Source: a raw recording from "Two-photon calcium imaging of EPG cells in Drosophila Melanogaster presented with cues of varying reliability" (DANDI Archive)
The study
The authors image EPG neurons, the head-direction (compass) cells of the Drosophila central complex, in head-fixed flies walking on an air-supported ball, with visual or wind cues of varying reliability. They ask how cue reliability shapes the head-direction signal and how cues are combined and learned.

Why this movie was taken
It is one recording of many, not chosen for what it shows. Fly 66 (adult female, 60D05/GCaMP7f) sees a bright stripe rotating in open loop, independent of her turns; its speed, direction and position are not in the file. Two-photon imaging of the protocerebral bridge, which runs across the frame; each half maps the full circle of directions. GCaMP7f brightens with calcium, a proxy for activity. Top: fluorescence, mean of 12 planes. Bottom: rise above each pixel's 20th percentile in the clip; leftover brain movement also shows there. Clip 0 to 29.88 s, 138 frames (about 0.22 s apart), two volumes averaged per frame, in-plane motion corrected, bleaching not corrected. Heading on the ball is recorded to 27 s, reaching -1165 degrees cumulatively. No scale; the picture may be rotated or mirrored.

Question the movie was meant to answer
How does EPG activity in the bridge behave over time while the stripe rotates independently of the fly's own turning?

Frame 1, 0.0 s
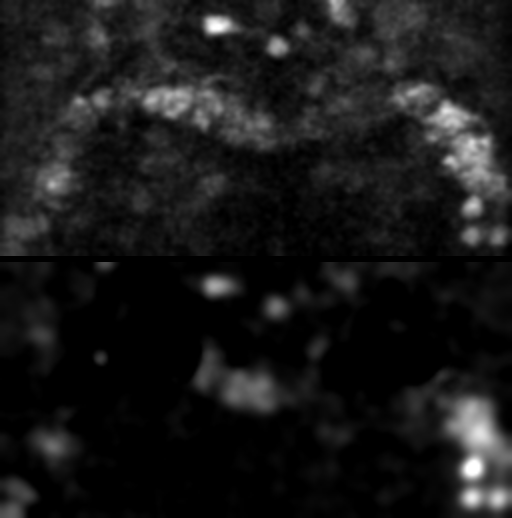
EPG neurons, the fly's compass cells, each receive input in one wedge of the ellipsoid body and send an axon to one glomerulus of the protocerebral bridge, the arched neuropil crossing this view. In other work, recurrent excitation and broad inhibition hold their activity in a single bump that acts as a heading estimate. Because each half of the bridge maps the full circle, the bump should appear here as two copies that move together, as imaged in other flies (PMC5440168). Self-motion signals shift the bump, while visual ring neurons, through inhibitory synapses that learn, anchor it to landmarks (PMC12724720). The rotating stripe, which ignores her turns, sets these two inputs against each other.

The network is already active and spatially selective. In one half, GCaMP7f is raised most in lateral glomeruli; in the other it is raised mainly near the midline, with a weaker lateral patch. This lateral-medial pairing fits two copies of one heading, since glomeruli run through the circle in the same sense along both halves, though the copies are unequal in strength. The round bodies above the arch are probably EPG cell bodies. Those beside the lateral end occupy the same spots in the first frame of another recording from this fly, so they probably come from the scan starting up rather than from calcium. One frame cannot show whether stripe or self-motion set this position.

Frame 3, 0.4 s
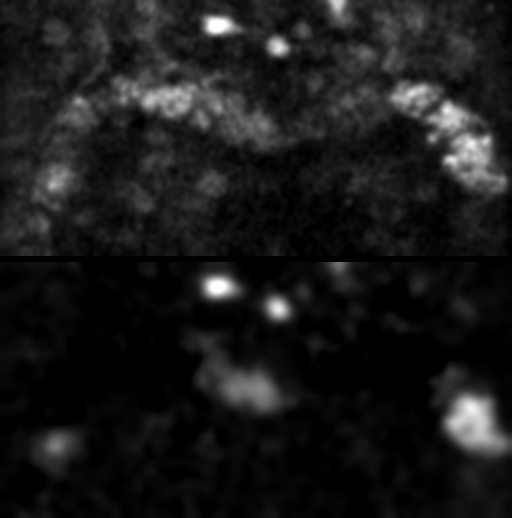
The EPG bump holds its place over these 0.4 s. GCaMP7f stays raised in the lateral glomeruli of one half and the medial glomeruli of the other, as expected if recurrent excitation sustains the active EPG cells while inhibition restrains the rest. A brief shoulder on both copies at 0.2 s, worth less than 30 degrees of the map, has mostly faded, so it does not count as a shift. The weaker lateral patch persists in the half with the medial copy. Opposite ends of each half represent neighbouring directions, so one bump near that seam could occupy both ends.

The round bodies beside the lateral end vanish within one frame, faster than GCaMP7f normally decays. This fits the start of the scan, when imaging depth may not yet be settled, and not EPG activity. It also makes the brightening of the bump between the first two frames unreliable as a change in activity. A hold this short cannot separate stripe from self-motion drive.

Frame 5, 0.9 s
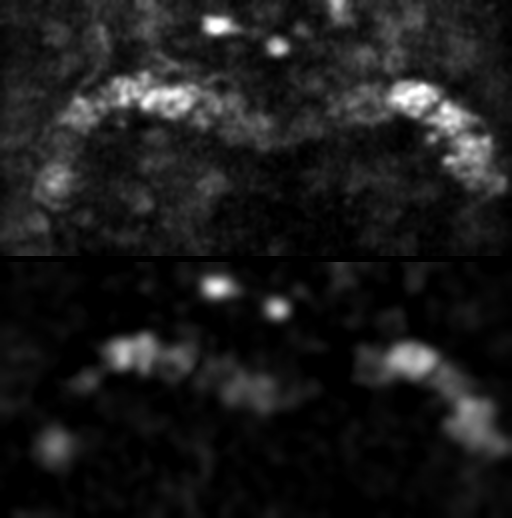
The EPG heading estimate shifts quickly, but only partly. Between 0.4 and 0.7 s, GCaMP7f rises in glomeruli nearer the midline in one half of the bridge and farther from it in the other, while the old sites lose about 40% of their rise. This matched change in two separate places is what two copies of one bump should do, and is hard to explain by brain movement. By 0.9 s the new peaks have strengthened only a little, so most of the move took about one frame.

The new peaks lie two to three glomeruli from the old ones, roughly 100 to 150 degrees. Glomeruli in between brighten less, which could mean a jump or a sweep too fast to resolve. The old sites then hold steady to 0.9 s, and the weak lateral patch, lost at 0.7 s, returns beside them. Slow indicator decay alone would not do this, so the cells near the seam probably stay partly active: the network may be switching between two positions, or briefly holding both.

Her ball record gives a net turn of only about 67 degrees in this first second, less than the shift. A faster turn out and back, or the stripe, could drive it.

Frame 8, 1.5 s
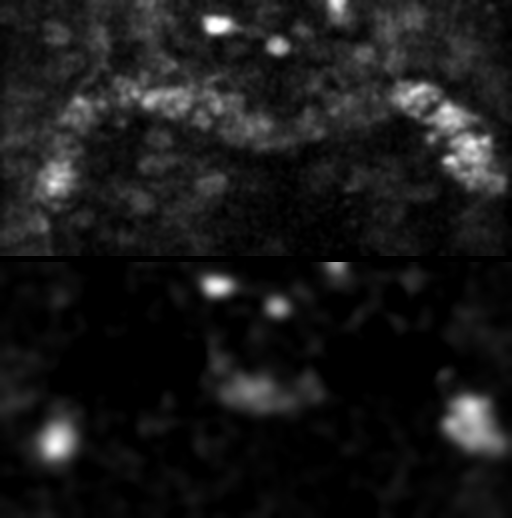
The EPG bump returns to its starting region, so the shift at 0.7 s was an excursion lasting about half a second. GCaMP7f in both displaced copies loses about three quarters of its rise within a frame and is gone by 1.3 s, while the original lateral and medial sites, which never went dark, strengthen.

The lateral patch in the half with the medial copy also climbs steadily and becomes the strongest EPG signal, and faint activity appears just across the midline. This is what a bump straddling the seam should do, occupying both ends of both halves, and the new balance puts it some 30 degrees past its position at 0.4 s.

A steadily rotating stripe alone would not send the bump out and back. A brief turn, or visual input pulling it back, could. The displaced peaks fade together in the two halves while the cell bodies above the arch hardly change, so falling EPG activity explains the fade better than brain movement in depth.

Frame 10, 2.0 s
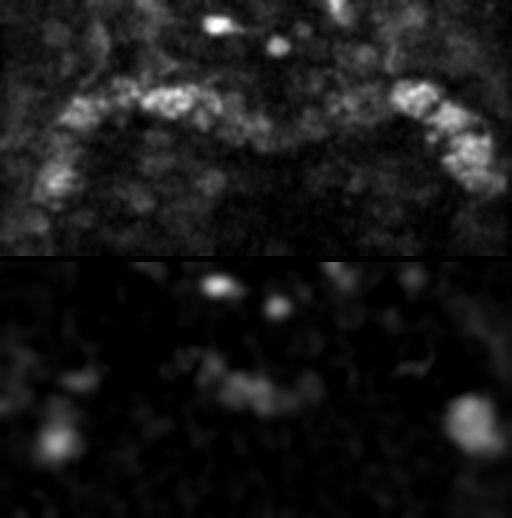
The EPG bump weakens while staying astride the seam of the map. GCaMP7f falls in the lateral glomeruli of both halves and near the midline, with the strongest lateral patch losing the most between 1.7 and 2.0 s. Less excitatory drive would do this: in other work, bump amplitude varies with the fly's turning speed (PMC5440168). Her ball record, read once a second, shows about 50 degrees of turning between 1 and 2 s against 67 the second before, too small and coarse a difference to establish that cause. The cell bodies above the arch dim only slightly, so brain movement in depth could contribute little.

At 1.7 s a neighbouring glomerulus brightens just inside that lateral patch, while faint activity spreads away from the midline in the opposite half. Both changes run the same way along the bridge, opposite to the 0.7 s excursion, as expected if the bump were creeping past the seam. By 2.0 s the activity across the midline has mostly faded, so the network has broadened or wavered rather than clearly shifted. There is still no steady stripe-like rotation.

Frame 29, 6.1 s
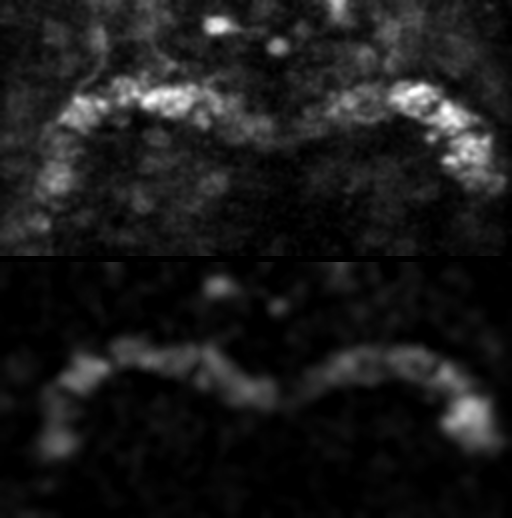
The EPG bump crosses the seam and then parks. Between 2.2 and 2.6 s it moves about 130 degrees, leaving the seam sites and forming two strong copies, one on the outer glomeruli short of the lateral tip in one half, the other mid-arm in the opposite half. It stays near there until 5.2 s, apart from a diffuse dip at about 4.1 s. GCaMP7f confined to these cells for over two seconds is what recurrent excitation with broad inhibition should sustain.

Her ball record shows under 30 degrees of turning from 2 to 4 s, so turning does not readily explain the crossing. It then shows about 104 degrees between 4 and 5 s, yet at 5.0 s the bump has hardly left its earlier place. Self-motion input is therefore not simply steering it; the stripe or weak integration could be why.

By 5.2 s one copy has spread toward the midline while the other is weighted away from it, the matched direction expected of one heading estimate. Activity becomes diffuse at 5.5 s, occupies the seam from 5.7 to 5.9 s, and spreads once more at 6.1 s, while she turns another 122 degrees. A fast sweep blurred by volume averaging and slow indicator decay, or a jump between weakly held positions, could produce these diffuse frames, so the direction of that move is open.

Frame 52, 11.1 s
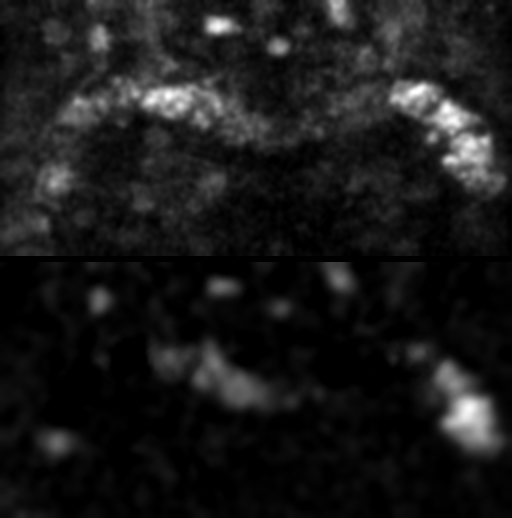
The EPG bump now makes a complete lap of the direction map. It is weak and bridge-wide until 6.5 s, then rests from 6.8 to 7.9 s just past the seam and steps to two strong mid-arm copies by 8.3 to 8.5 s. From 9.2 to 9.6 s, GCaMP7f shifts toward the midline in one half and toward the lateral tip in the other. It then occupies the seam, re-enters both arms by 10.0 s, forms two compact copies at 10.5 s and runs the same way back to the seam by 11.1 s. The diffuse frame at 10.0 s falls during this wrap-around, so a fast sweep, with old calcium still decaying, can produce such frames.

The far lateral tip brightens as its half's medial glomeruli do, which supports one bump straddling the seam.

One lap in about 1.7 s is roughly 210 degrees per second. Her ball record gives about 209 degrees of net turning from 9 to 11 s, near 105 degrees per second, or half the bump's pace. The stripe probably pulls the bump through visual ring neurons, but this turning may add to it. Slower stretches near the seam and mid-arm suggest an uneven pace.

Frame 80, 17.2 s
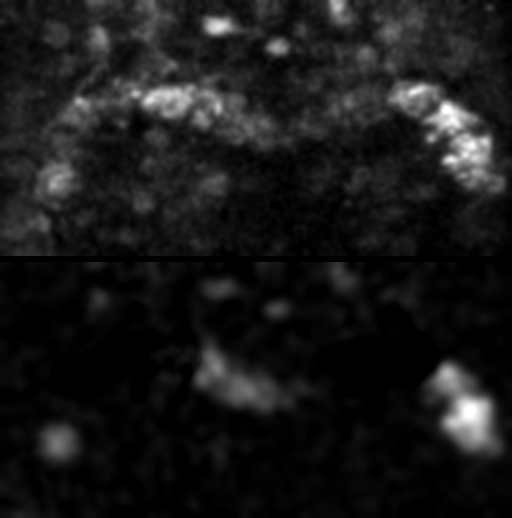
The EPG network runs another full lap of its direction map in the sense seen at 9.2 to 11.1 s, after a long stretch near the seam. The bump rests there until 12.0 s, appears faintly mid-arm at 12.2 to 12.4 s, and is back at the seam from 12.6 to 13.7 s. It forms strong mid-arm copies at 14.2 to 14.4 s and moves seamward by 15.0 s. After a backward step by both copies at 15.3 to 15.5 s, GCaMP7f jumps to the seam by 15.7 s. At 15.9 s both lateral tips and the midline are active together; the far tip then hands over to its outer arm while the midline hands over to the opposite arm. This ordered handover strongly supports one bump crossing the seam. Two compact copies follow at 16.6 s and slide back to the seam by 17.2 s.

This last lap takes about 1.5 s, close to 240 degrees per second. From 15 to 17 s her ball record shows a net turn of only about 15 degrees, so bursts of turning do not readily explain it and the stripe becomes the likelier drive, acting through visual ring neurons. The backward step shows that the drive is not smoothly followed. The bump is strong at the seam as well as mid-arm, with a peak at 13.3 s, so neither place weakens it in itself.

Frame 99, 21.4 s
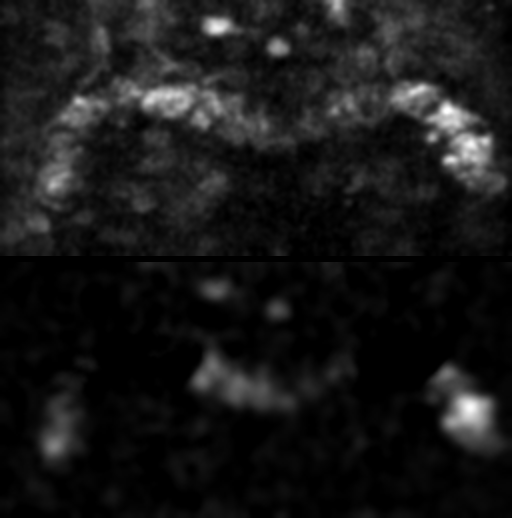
The EPG bump stops lapping here and swings back and forth, then loses its compact form. From 17.4 to 18.1 s both copies retreat about 160 degrees from the seam to mid-arm, against the lap direction, through the glomeruli in between; by 19.2 s they have run forward to the seam again. From 19.6 to 20.1 s, GCaMP7f spreads from the lateral tip toward mid-arm in one half and from the midline outward in the other, so both copies again move backward, perhaps 90 degrees. By 20.5 s they are back beside the seam. From 20.7 to 21.2 s EPG activity is weak along nearly the whole bridge, then gathers at the seam again by 21.4 s.

The diffuse phase could be a lap too fast to resolve, but no compact mid-arm copies appear, so competing inputs may have briefly weakened the bump. Smooth following of a constant-speed stripe would not reverse. Turning is not an obvious cause either: her ball record shows net turns of 14 and 6 degrees in the seconds of the two retreats, although a quick turn out and back between samples would be missed. The forward run at 18 to 19 s does coincide with a turn, of about 68 degrees.

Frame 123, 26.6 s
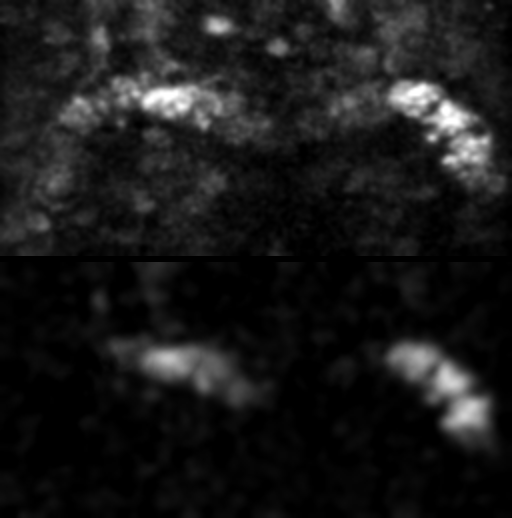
The EPG network again holds one compact, paired bump, and it swings instead of lapping. It first crosses the seam in lap order, reaching mid-arm by 22.0 s, and holds there to 22.5 s. It then runs to the seam at 22.9 to 23.3 s and retreats to mid-arm by 24.0 s. The same swing repeats: from 24.6 to 25.1 s GCaMP7f shifts toward the midline in one half and toward the lateral tip in the other, stays there at 25.3 s, is weak and broad at 25.7 s, and re-forms mid-arm by 26.0 s. It holds to 26.2 s, then heads seamward again through 26.6 s.

Both returns are backward, since the glomeruli between light in reverse order while the far lateral tip, which a seam crossing should light, dims or stays dark. Pauses give strong, compact copies, whereas transit is dim, probably because volume averaging and slow indicator decay smear a fast bump.

Steady stripe rotation alone does not predict reversals. Her ball record shows about 142 degrees of turning at 22 to 23 s and 59 at 24 to 25 s, when the bump runs forward, but only 6 at 23 to 24 s and 22 at 25 to 26 s, when it retreats. Turning may therefore help the forward runs, or follow the stripe as they do, but she does not visibly turn back to produce the returns.

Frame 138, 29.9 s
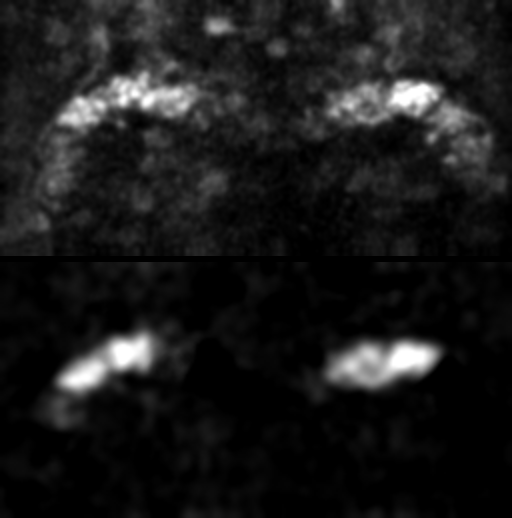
The EPG bump mostly lingers mid-arm, then makes a quick, unresolved move. It first retreats from its seamward position at 26.6 s to mid-arm by 27.3 s and stays there to about 28.2 s. By 28.8 s the GCaMP7f copies have crept about 50 degrees toward the midline in one half and toward the lateral tip in the other. At 29.0 s both copies step back outward, and at 29.2 to 29.4 s the bridge is dim almost end to end, with both lateral ends lit. By 29.7 s two compact copies have re-formed mid-arm, and they strengthen in place at 29.9 s, about 45 degrees short of the 27.9 s position.

The network may have crossed the seam or retraced its path. The far lateral end lights during the dim phase and leaves a faint trailing patch, as in a forward crossing. Against this, the copies had just stepped back, and the glomeruli beside the midline, active whenever the bump rests at the seam, barely brighten. A crossing fast enough to blur within one frame, or a bump that weakens and re-forms, would both fit.

Laps, pauses and reversals suggest that the stripe pulls the compass without fully controlling it. The stripe's position is not recorded, and her ball record ends at 27 s, so that remains a guess.

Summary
EPG neurons represent heading as a bump of activity, copied in the two halves of the bridge. In other work, recurrent excitation and inhibition sustain it, turning signals shift it and plastic visual inputs anchor it. Here GCaMP7f starts near the seam of the map, makes a brief partial excursion at 0.7 s and returns. The bump crosses the seam at 2.4 s and parks mid-arm until 5.2 s, with diffuse bridge-wide activity at 4.1, 5.5 and 6.1 s.

From about 8 to 17.4 s it runs mostly forward, net between three and four turns, with clear laps at 9.4 to 11.1 and 15.7 to 17.2 s and ordered handover across the seam. After 17.4 s it mainly swings between mid-arm and seam: it retreats at 17.4 to 18.1, 19.4 to 20.1, 23.3 to 24.0 and 25.3 to 26.0 s. The clip ends with two strong, compact copies mid-arm.

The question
The movie answers partly. EPG activity keeps two coordinated copies and moves by pauses, fast sweeps, laps and reversals. It does not follow a smooth rotation throughout. Her turning, known each second to 27 s, explains little of this over the whole record: the lap at 15.7 to 17.2 s happens with about 15 degrees of net turning, and the retreats come without a matching turn back. In three recordings from two other flies of this study, the bump circles steadily at about 65 or 93 degrees per second, even through stretches with little turning, so an open-loop stripe can probably drive laps. From 8 to 17.4 s this bump best fits a rotation of about 183 degrees per second. That favours visual drive, incompletely followed, but without the stripe's position tracking cannot be measured.

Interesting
1. The later swings recur about every 1.9 s, the same period as the laps. One periodic drive, perhaps a stripe circling in about 1.9 s, may carry the bump fully at first and only drag it part way later. After 17 s forward runs tend to coincide with her turns, but over only ten seconds of record, and she may herself be following the stripe. Aligning decoded bump position with stripe and finely sampled ball traces, then stopping the stripe, would test this.

2. The outer-arm EPG cells peak roughly a fifth higher after 8 s than during the parked bump at 2.6 to 5.2 s. Stronger visual anchoring or arousal could do this. I am unsure, because two cell bodies above the arch dim by about 40% over the clip while a third brightens, so drift in depth is possible. A calcium-insensitive red marker and repeated trials would separate these.

3. At the seam the lateral glomeruli consistently show a larger rise than the midline ones, by about one and a half to two times in the clearest pair. Because this recurs at every visit, whatever she is doing, indicator level or imaging geometry explains it better than turning-related input to one side. Scaling each glomerulus to its own baseline in several flies would test this.

